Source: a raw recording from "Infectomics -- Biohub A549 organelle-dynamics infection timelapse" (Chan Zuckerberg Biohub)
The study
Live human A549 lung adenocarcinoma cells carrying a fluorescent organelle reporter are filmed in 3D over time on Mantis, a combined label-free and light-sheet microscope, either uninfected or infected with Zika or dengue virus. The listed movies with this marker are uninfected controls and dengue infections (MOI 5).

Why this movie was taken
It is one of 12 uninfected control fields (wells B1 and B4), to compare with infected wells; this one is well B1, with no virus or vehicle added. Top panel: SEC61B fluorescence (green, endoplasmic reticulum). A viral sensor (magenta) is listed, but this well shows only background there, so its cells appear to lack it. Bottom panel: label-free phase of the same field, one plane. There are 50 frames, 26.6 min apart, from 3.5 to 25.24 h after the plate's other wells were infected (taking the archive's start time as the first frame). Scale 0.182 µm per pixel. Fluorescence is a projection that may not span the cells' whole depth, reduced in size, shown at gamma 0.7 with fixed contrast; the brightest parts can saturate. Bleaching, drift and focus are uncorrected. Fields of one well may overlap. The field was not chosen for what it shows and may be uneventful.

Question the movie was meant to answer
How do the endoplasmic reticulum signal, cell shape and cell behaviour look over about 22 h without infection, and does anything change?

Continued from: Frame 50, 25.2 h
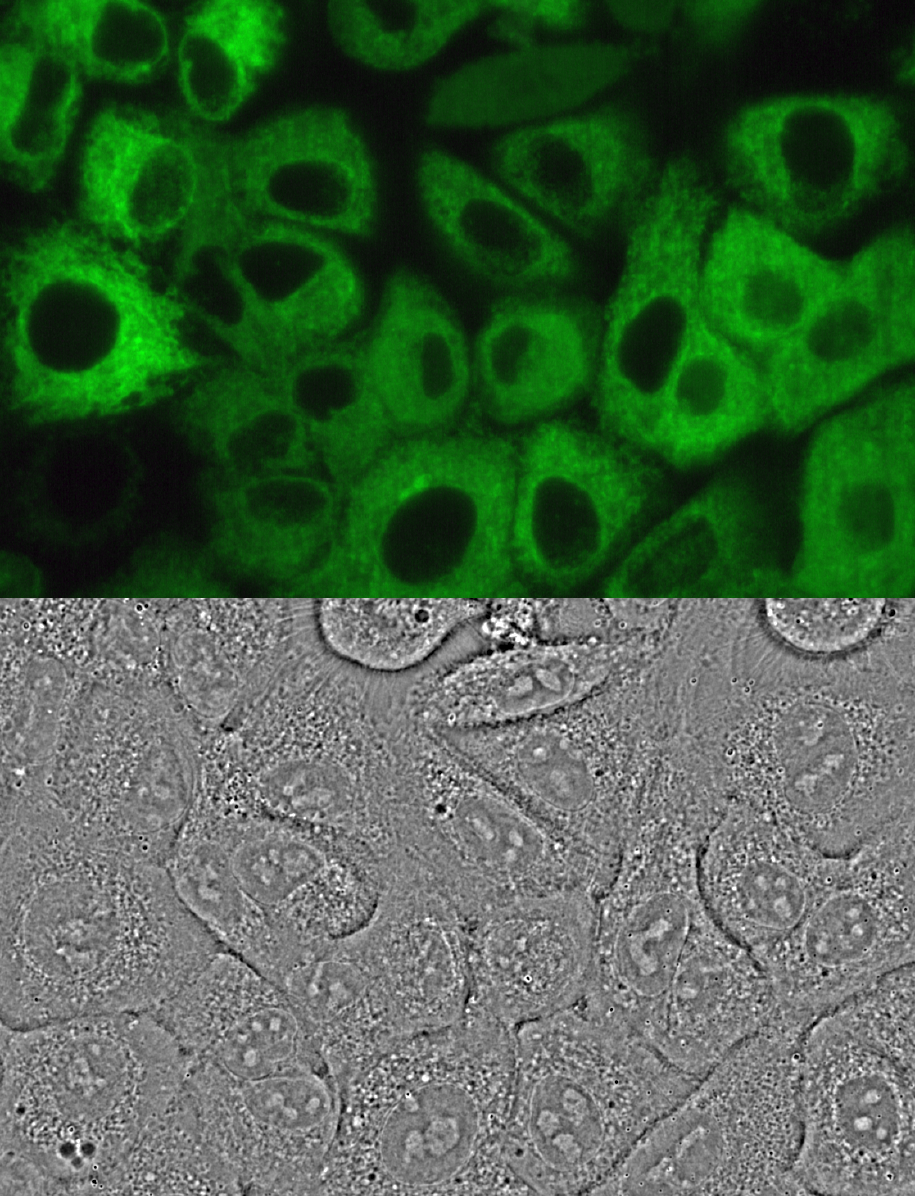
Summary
The ER in these uninfected A549 cells wraps the nucleus, fills the cytoplasm and reorganises with the cell cycle. From 3.5 to about 7.9 h, cells stayed mostly in interphase, shifting their margins and nuclear shapes, although one cell cut by the upper edge probably divided at 6.2–6.6 h. The bright edge cell compacted its ER and then respread by 7.0 h, without dividing. Eleven divisions followed in view: three at 8.4–9.3 h, one each at about 10.6 and 11.9 h, then six from 17.3 to 24.8 h. Dividing cells rounded on retraction fibres, probably through cortical tension and reduced adhesion. In cells with a clear ER pattern, ER was excluded from a clearing that probably held chromosomes and spindle, then rimmed the daughters' enlarging nuclei as nucleoli returned, usually within an hour. Labelled sisters mostly had similar ER signal. Respreading cells and daughters filled much of the free edge, so the patchy sheet at 3.5 h was crowded by 25.2 h, when two more cells had rounded on retraction fibres.

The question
Partly answered. Without infection, cells stayed attached, moved, divided and crowded together, and none clearly died within the sheet. ER stayed perinuclear and spread through the cytoplasm, with large changes mainly at mitosis (8.4–11.9, 16.8–20.4 and 22.6–24.8 h) that largely reversed. Interphase ER also varies without virus: the bright edge cell compacted with a lobed nucleus (4.4–7.0 h), and a lower-edge cell gathered ER into coarse patches that smoothed again (6.6–8.4 h). Mean reporter signal in labelled areas fell by about 36%, and the central cell dimmed by over 40% by 23 h without dividing, so dilution by division cannot be the only cause. Similar dimming (36–49%) in two other uninfected fields of this well and two dengue fields suggests a largely shared cause, such as bleaching, though lower expression and focus are not excluded. This field alone cannot show which changes are specific to dengue.

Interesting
1. Some nuclei kept or gained ER-filled notches long after division. The fifth divider showed one from 3.5 h until about 11 h; one first-pair daughter kept one for over four hours; a fourth-pair daughter became scalloped five to six hours after division with nucleoli intact. These could be invaginations shaped by cytoskeletal force or uneven nuclear reassembly. Confidence is moderate, since rotation and focus also change outlines. Lamin and chromatin labels in full 3D stacks would test this.

2. A cell with one large and one small nuclear outline formed one mitotic clearing (19.9 h) and two daughters. One daughter had a single nuclear outline; the other showed two ER-free patches at 20.4 h that became one waisted outline. Mitosis may gather separated chromatin into one spindle, although lobes of one nucleus could look similar. Confidence is low; histone and tubulin imaging with chromosome counts would test it.

3. One evenly labelled cell, with nearly equal nuclear and cytoplasmic signal, passed this pattern to both daughters by 18.6 h, so its reporter may be truncated, soluble or mislocalised. A similar cell appears in another well, so this may be a minority state of the line. Confidence is moderate for the inheritance and low for the cause, as autofluorescence is possible. An independent ER marker, photobleaching recovery, and cloning with reporter sequencing would distinguish these.

